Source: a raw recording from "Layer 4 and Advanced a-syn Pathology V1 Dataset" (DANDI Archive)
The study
Alpha-synuclein preformed fibrils, which seed Lewy-like aggregates, were injected into mouse primary visual cortex (V1). Neuronal calcium was then imaged in vivo, in layer 4 at 3-6 months and in another mouse line at 11-13 months.

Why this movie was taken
It is one of many recordings collected to follow V1 activity after injection, not chosen for its content, and may be uneventful. It shows live Scnn1a-Cre:GCaMP8s mouse 1238, 4 months after injection; whether it received fibrils or was a control is not stated. The run is labelled DG, read as drifting gratings; stimulus times are not stored. Two-photon GCaMP8s, mainly in layer 4 excitatory neurons, brightens when they fire; it does not label aggregates. Left: fluorescence, fixed contrast. Right: same field, dF/F from 0% (black) to +69% (white) against each pixel's 30th percentile in this clip, so decreases and steady signal are not shown; speckle is noise, embossed edges are motion. The clip covers 59.6 s of a longer run: 150 frames, 0.4 s apart, each averaging four raw frames (10 Hz), so fast transients are blurred. Frames are rigidly aligned and smoothed; bleaching is uncorrected. Scale not recorded; orientation may be rotated or mirrored.

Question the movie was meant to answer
Which cells, if any, change in fluorescence during the visual stimulation run, when, and are changes isolated or shared across the field?

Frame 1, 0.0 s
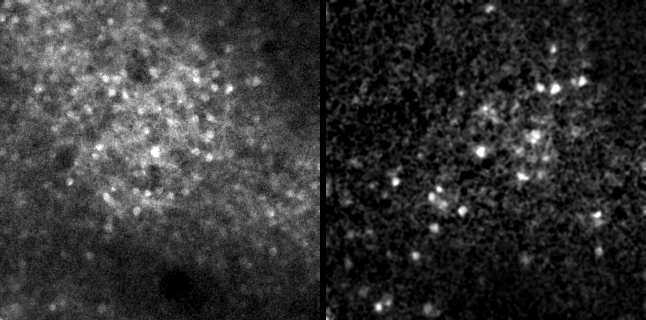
Layer 4 excitatory neurons of mouse V1 are the cells on view, small and densely packed, their somata set in a haze of labelled dendrites and axons. The larger dark gaps are probably blood vessels, which carry no indicator. In healthy cortex these neurons receive visual drive from the thalamus, amplify it through recurrent connections and pass it mainly to layer 2/3, while local inhibition keeps firing brief and selective. Spikes open voltage-gated calcium channels, and the calcium that enters brightens GCaMP8s. Drifting gratings should recruit different subsets according to orientation, direction and receptive-field position. The wider study asks whether seeded alpha-synuclein pathology disturbs this activity, but this mouse's treatment is unstated and aggregates are not visible here.

The network is already sparsely active as the clip opens. About twenty compact, soma-sized spots stand above their own baselines, scattered across the field with a few close neighbours, while most visible cells do not. One neuron near the centre is bright in both raw fluorescence and dF/F, so its calcium is probably raised, although a soma moving into focus would also brighten in both. Other bright somata with little dF/F may simply express more indicator or hold steady calcium. Without stimulus times, this activity could be grating-evoked or spontaneous.

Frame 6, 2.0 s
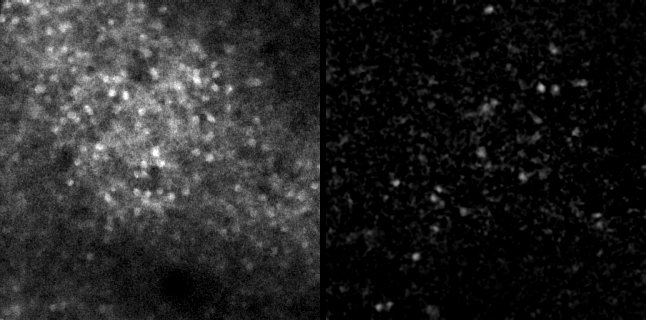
The active layer 4 neurons are quietening together, with no comparably strong new group taking over. The central neuron loses about 40% of its dF/F by 0.8 s and roughly 60% by 1.2 s, although its raw soma still looks bright. A cell to its left, beyond the central cluster, stays bright until about 1.6 s before fading, and two neighbouring somata in the upper right keep a weaker signal at 2.0 s. If these are calcium transients, firing has probably slowed and pumps and exchangers are clearing calcium, with the indicator's own decay smoothing the fall. The staggered fading would then reflect different spike histories. A grating ending, adaptation or the end of a spontaneous episode could each explain it.

Tissue movement is a serious alternative. Edges emboss at 0.8 s, and by 2.0 s the somata around the central vessel-like gap are sharper, with one on its right flank that was not visible at 0.0 s now distinct, which points to a small depth shift. The field-wide dimming of dF/F at 2.0 s is therefore not clear evidence of network silence.

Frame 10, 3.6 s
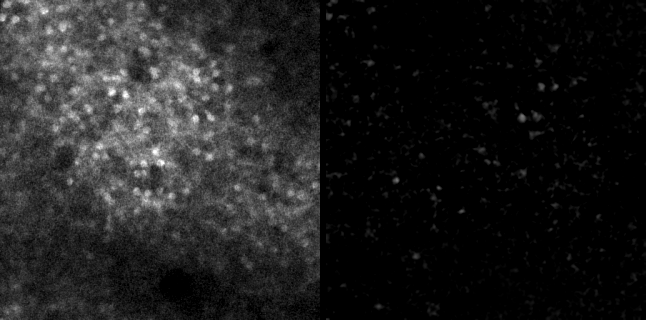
Layer 4 activity sinks to its lowest point so far in dF/F, then one neuron begins to rise. Most remaining dF/F spots fade by 3.2 s, and the fine signal between somata falls with them. The shared dimming exaggerates this lull: relative to their own surroundings, the cells active at the start are still typically 15-20% brighter at 2.8-3.2 s, so their calcium is probably clearing gradually rather than stopping at once. The shared fall could mean less calcium in the labelled dendrites and axons as recurrent and thalamic drive eases, but vessel-like gaps also become more distinct, so a continuing focus shift could contribute.

Against this background, a soma right of centre is faint at 2.8-3.2 s and clearly brighter at 3.6 s in both dF/F and raw fluorescence, with a weaker rise in its immediate neighbour. This is probably a small, local calcium rise from a few spikes, though it rests mainly on one frame and the speckle also returns slightly.

The upper-right pair and a lone soma on the left stay weakly raised throughout. Such persistence suggests continued low-rate firing, slow calcium clearance or a focus-related baseline offset, rather than one brief transient.

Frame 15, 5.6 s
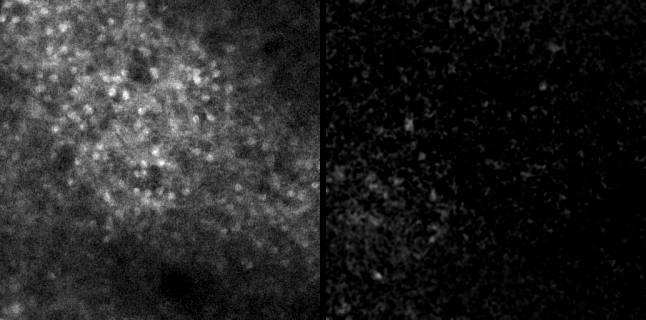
Individual layer 4 neurons now rise and fall in turn rather than as one group. The soma right of centre that brightened at 3.6 s declines slowly through 5.2 s and is low by 5.6 s, supporting a small calcium rise over a one-frame flicker. A soma on the right flank of the central vessel-like gap rises from 4.0 s, peaks at 4.8 s in dF/F and fades sharply by 5.2 s. The lone left soma persists faintly and gains a neighbour, strongest at 4.4-4.8 s. Near the lower-left corner, one spot peaks at 4.8 s and fades, while another remains raised through 5.6 s. By 5.6 s a further soma, in the left half of the dense region and away from the lone one, has begun to rise. These staggered time courses suggest brief, separate spike groups, grating-evoked or spontaneous.

Diffuse signal returns broadly from 4.4 s, but by 5.6 s it is concentrated in the lower left. Local calcium in labelled dendrites and axons could produce this, yet raw fluorescence there is dim and barely changes, so noise over a low baseline or a slight tissue tilt is as plausible.

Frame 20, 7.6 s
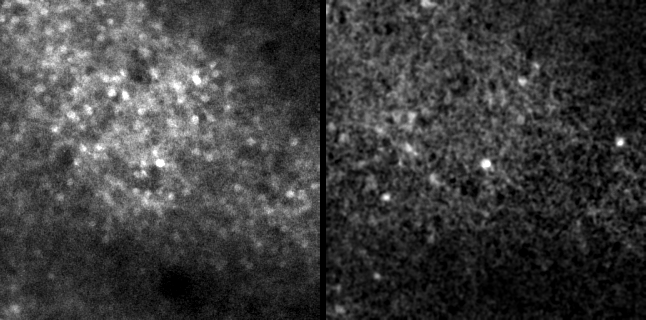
Layer 4 moves from isolated activity to a broader rise with a few strongly active neurons. The soma in the left half that appeared at 5.6 s strengthens from 6.0 s, peaks at 6.4 s and falls by 6.8 s, a rise and fall within about 1.5 s that fits a short spike burst. It is not the lone left soma seen earlier, which has by now faded almost to its baseline. As the peaking cell fades, the lone soma's neighbour in the lower left and another cell near the right edge begin to rise at 6.8 s. Both are bright by 7.2 s, when the right-flank soma of the central gap, briefly raised at 4.8 s, joins them and grows brighter by 7.6 s. The gap and right-edge cells also brighten in raw fluorescence, so these are probably calcium transients from bursts of spikes.

Diffuse signal climbs from 6.8 s across the densely labelled tissue, but little in the dark lower region, where the dF/F display is damped. Calcium rising in dendrites and axons under shared drive, from a grating or a change in brain state, would fit. Some somata below the central gap dim as others sharpen, so a depth shift may contribute.

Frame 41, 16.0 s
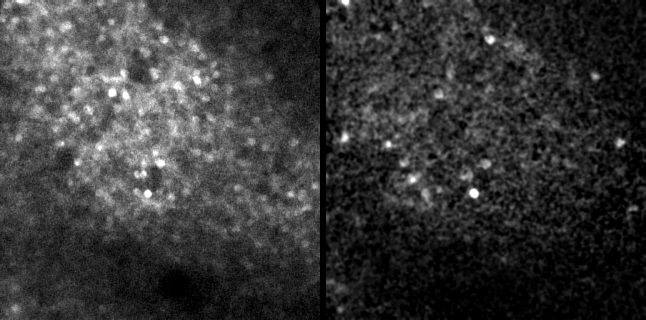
Layer 4 passes from one small active group, through a reduced phase, to a larger and mostly different set of neurons. The right-flank soma of the central gap is still bright at 8.8 s, when two upper-right somata, not the pair active at the start, have risen strongly. One of these stays high at 10.4 s while its partner is lost and the gap cell weakens, probably because their spike bursts ended at different times. Activity thins at 10.4-12.0 s but does not stop: the gap and upper-right cells remain clearly raised, and a new neuron near the upper edge peaks at 12.4-12.8 s. A second right-edge neuron, separate from the one active at 7.6 s, is mildly raised at about 11.6-14.8 s.

One soma left of and below the gap flashes at 14.4 s. The cell just below the gap rises at 14.8 s and soon becomes the strongest, bright also in raw fluorescence, and by 16.0 s about ten cells are scattered across the field. The right-edge neuron active at 6.8-10.0 s is raised again from 15.2 s, suggesting repeated recruitment. A new grating or a spontaneous episode could explain this turnover.

The diffuse signal collapses at 10.4 s even in weakly labelled tissue, so altered focus or detected light is as plausible as reduced neuropil calcium.

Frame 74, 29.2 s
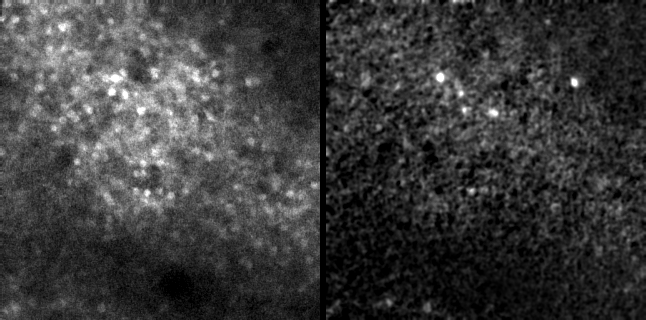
Layer 4 runs down to another lull, then a small new group becomes active. The cell just below the central gap stays bright to about 18.8 s, but by 21.6 s most of the cells raised at 16.0 s are low, and the soma on the right flank of the gap and one left soma stand out. The gap cell begins to fade first and the left cell follows from about 24 s. A soma on the gap's left flank then peaks at 24.8 s, and few clear somatic signals remain by 25.6-27.2 s. Staggered ends to firing followed by calcium clearance would explain this.

One right-side soma is raised from 28.0 s. A cell beside the upper-centre gap joins it at 28.8 s, and by 29.2 s about four cells near that gap are raised, the brightest also strong in raw fluorescence. Because they join within about 0.8 s, they could be a locally co-recruited subset, driven by a grating or by recurrent input.

However, the raw field looks softer from 28.4 s, the right-flank gap soma and a bright upper-right soma dim, and soma-sized patches on the left drop below the surrounding dF/F. The imaged plane has probably shifted, so some apparent recruitment may be cells entering focus.

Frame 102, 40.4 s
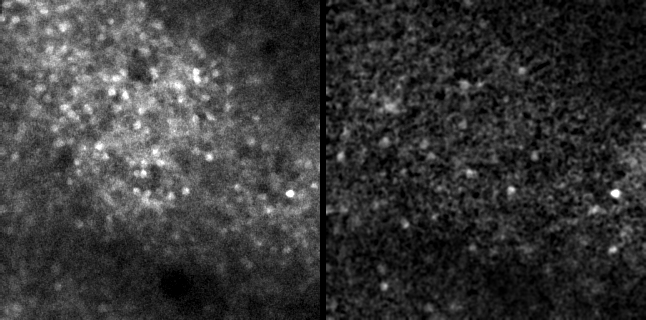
Layer 4 goes through a broad recruitment, then hands activity to a new set of neurons until one cell dominates. At 30.0-30.4 s diffuse fluorescence reaches its highest level so far and roughly eighteen somata stand above their surroundings, spread from the upper-centre gap to the lower right, so this is shared recruitment rather than one cell's burst. Depth remains a caution, since the field was soft just before. The upper-centre group has mostly faded by 32.8 s. Other somata come on in sequence: one toward the upper right from 31.6 s, two in the upper left and centre from 32.8 s, and a second upper-right cell from 33.6 s. Most fade by 35.6-37.6 s, but the last lingers weakly to 40.0 s.

The second right-edge neuron, not the one active at 7.6 and 16.0 s, is weakly raised from about 32 s, jumps at 35.6-36.0 s and stays bright through 40.4 s in both dF/F and raw fluorescence. GCaMP8s clears much faster than this after spiking stops (half-decay about 0.2 s in fly visual neurons, PMC10060165), so this cell probably keeps firing, perhaps to a preferred grating or in a spontaneous episode. One such cell is not evidence of pathological hyperexcitability.

Diffuse dF/F collapses field-wide at 34.8-35.2 s while active somata remain, so their signals are not just the shared fluctuation, which may be optical. By 40.4 s it returns with several weak, scattered somata, possibly renewed recruitment.

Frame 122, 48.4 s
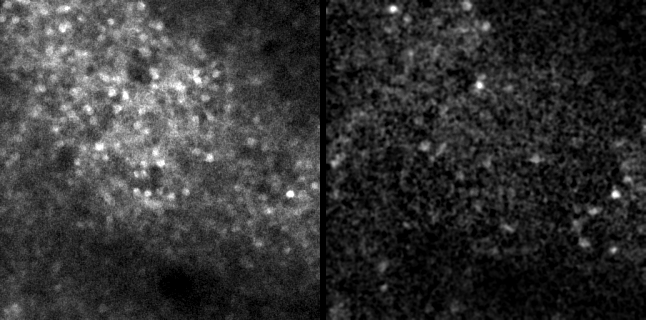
Layer 4 has a short shared rise, then keeps one neuron elevated while others take brief turns around it. Diffuse signal is high at 40.4-41.6 s with about ten somata raised, and falls away at 42.4-43.2 s. The second right-edge neuron stays raised through 48.4 s in both raw fluorescence and dF/F, so its signal has now lasted about 13 s, with dips near 42.4 and 46.0-46.8 s that coincide with field-wide dimming. That favours continued or repeated spiking over one slowly clearing burst, although a lasting focus offset could contribute.

A lower-left soma and one on the left flank of the central gap are strong at 41.6 s; by 43.2 s the first has halved and the second is nearly gone. A soma left of centre then rises at 44.8 s, and the central cell that was active at 33.6 s fires again at 46.8-47.2 s. By 48.4 s the central cell is lost, the left one has dimmed, and a soma flanking the upper-centre gap is bright. A cell near the upper edge has also been raised since 44.8 s. Brief, separate spike bursts fit this turnover, evoked or spontaneous.

Diffuse signal returns at 48.4 s along with weak lower-right somata, some raised at 40.4 s. Central-gap somata look sharper in between, so returning focus may explain these cells better than shared recruitment.

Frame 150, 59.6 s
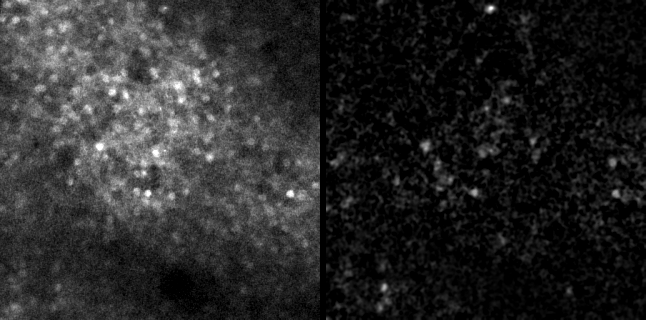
Layer 4 ends the clip still active in a few neurons at a time, while its most persistent cell finally quietens. The second right-edge neuron remains bright through most of 51.6-57.6 s, then stays weaker at 59.6 s even as diffuse signal returns, so its firing has probably slowed after more than 20 s of sustained or repeated spiking. Its dips near 50.8, 54.4 and 58.4 s fall with the whole field, though it loses more than its surroundings do, so they may be partly real pauses. A neighbour at the field edge is raised at about 53.2-54.4 and 55.6-57.6 s, then lost, probably reflecting its own spike bursts.

A soma near the upper edge on the left is raised through 52.8-57.2 s, and one right of centre through about 53.2-58.0 s. The soma just below the central gap is weakly raised at 52.8 and 57.2-57.6 s, and more strongly at 59.2-59.6 s. The left-of-centre soma fades and returns by 59.6 s, and a different cell beside it is active in between. Another neuron near the upper edge appears suddenly at 59.6 s, bright in raw fluorescence.

Diffuse signal collapses at 50.4-50.8, 54.4-54.8 and 58.0-58.8 s, about 4 s apart, dimming active cells too, and raw somata look softer at 59.6 s, so focus may exaggerate this last recruitment. Mostly separate somatic transients ride on shared, possibly optical fluctuations; tuning and pathology remain unresolved.

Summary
Layer 4 excitatory neurons receive thalamic input, amplify it through recurrent connections and are held sparse by inhibition. Their spikes admit calcium, which brightens GCaMP8s until pumps and exchangers clear it. About twenty neurons were raised at 0.0 s. Most faded from dF/F by 2.8-3.2 s, but relative to their surroundings they declined over about 5 s, because the whole field dimmed at the same time. Small, changing groups followed: single somata at 3.6-6.4 s, a few stronger cells at 7.2-10 s and about ten at 16.0 s. The broadest later recruitment came at 30.0-30.4 s, with roughly eighteen cells, then new subsets at 31.6-34 s and a shared rise at 40.4-41.6 s, with lulls between. From about 35.6 s one right-edge neuron dominated: strong until about 41 s, varying to about 47 s, then strong near 48, 52 and 56 s, and weaker by 59 s. It is not the right-edge cell that was active at 7.6 and 16.0 s. Diffuse signal rose and collapsed by about 10-15% across the field, probably partly through focus changes.

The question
Partly answered. Individual neurons clearly change, mostly in scattered, shifting subsets. The soma just below the central gap at 16.0 s and the right-edge neuron at 40.4 s are the firmest examples, bright in both raw fluorescence and dF/F while most neighbours are not. The changes at 0.0-3.6 and 29.6-32 s are shared across many cells, as are the diffuse rises and collapses (for example 10.4, 34.8-35.2, 42.4, 50.4 and 54.4 s), but movement or detected light could contribute to these. Without stimulus times, the movie cannot show whether any change was grating-evoked, or reveal tuning. With treatment unstated and no aggregate label, it says nothing about pathology.

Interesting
1. The right-edge neuron goes from low signal, with a mild rise at 11.6-14.8 s, to more than 20 s of elevated fluorescence. This could reflect grating-locked drive, a change in brain state or altered excitability. The late increase is fairly certain. The apparent bouts about 4 s apart are less so: their dips coincide with field-wide dimming, though the soma also dips relative to its surroundings. Test it with stimulus logs, running and pupil records, and full-rate traces.

2. Somata near the upper edge and at the centre are raised at both 0.0 and 59.6 s. The same subset may be recruited again, but fine structure in otherwise inactive tissue also shifts slightly back toward its opening pattern at 59.2-59.6 s, so a returning focal plane is at least as likely. Confidence in a neural repeat is low; repeat identical gratings and compare cell-by-cell reliability with a structural red marker for focus.

3. Diffuse signal fluctuates with a weak 3.5-4 s rhythm. Three of four other grating recordings from this dataset, one of them from this mouse, show a clear rhythm near 4.0 s in field brightness, while a spontaneous run from this mouse a month earlier does not, so a grating cycle may pace it. The swings scale with tissue brightness, which argues against a simple addition of stray screen light. Shared axonal and dendritic calcium or arousal could drive them, but blood-volume changes or motion might too: in mice expressing calcium-insensitive GFP, gratings lowered two-photon fluorescence and running raised it by about 1% (PMC12119086), well below the swings here. Confidence in stimulus pacing is moderate and in a neural cause low to moderate; compare with a calcium-insensitive fluorophore, stimulus logs and behaviour.

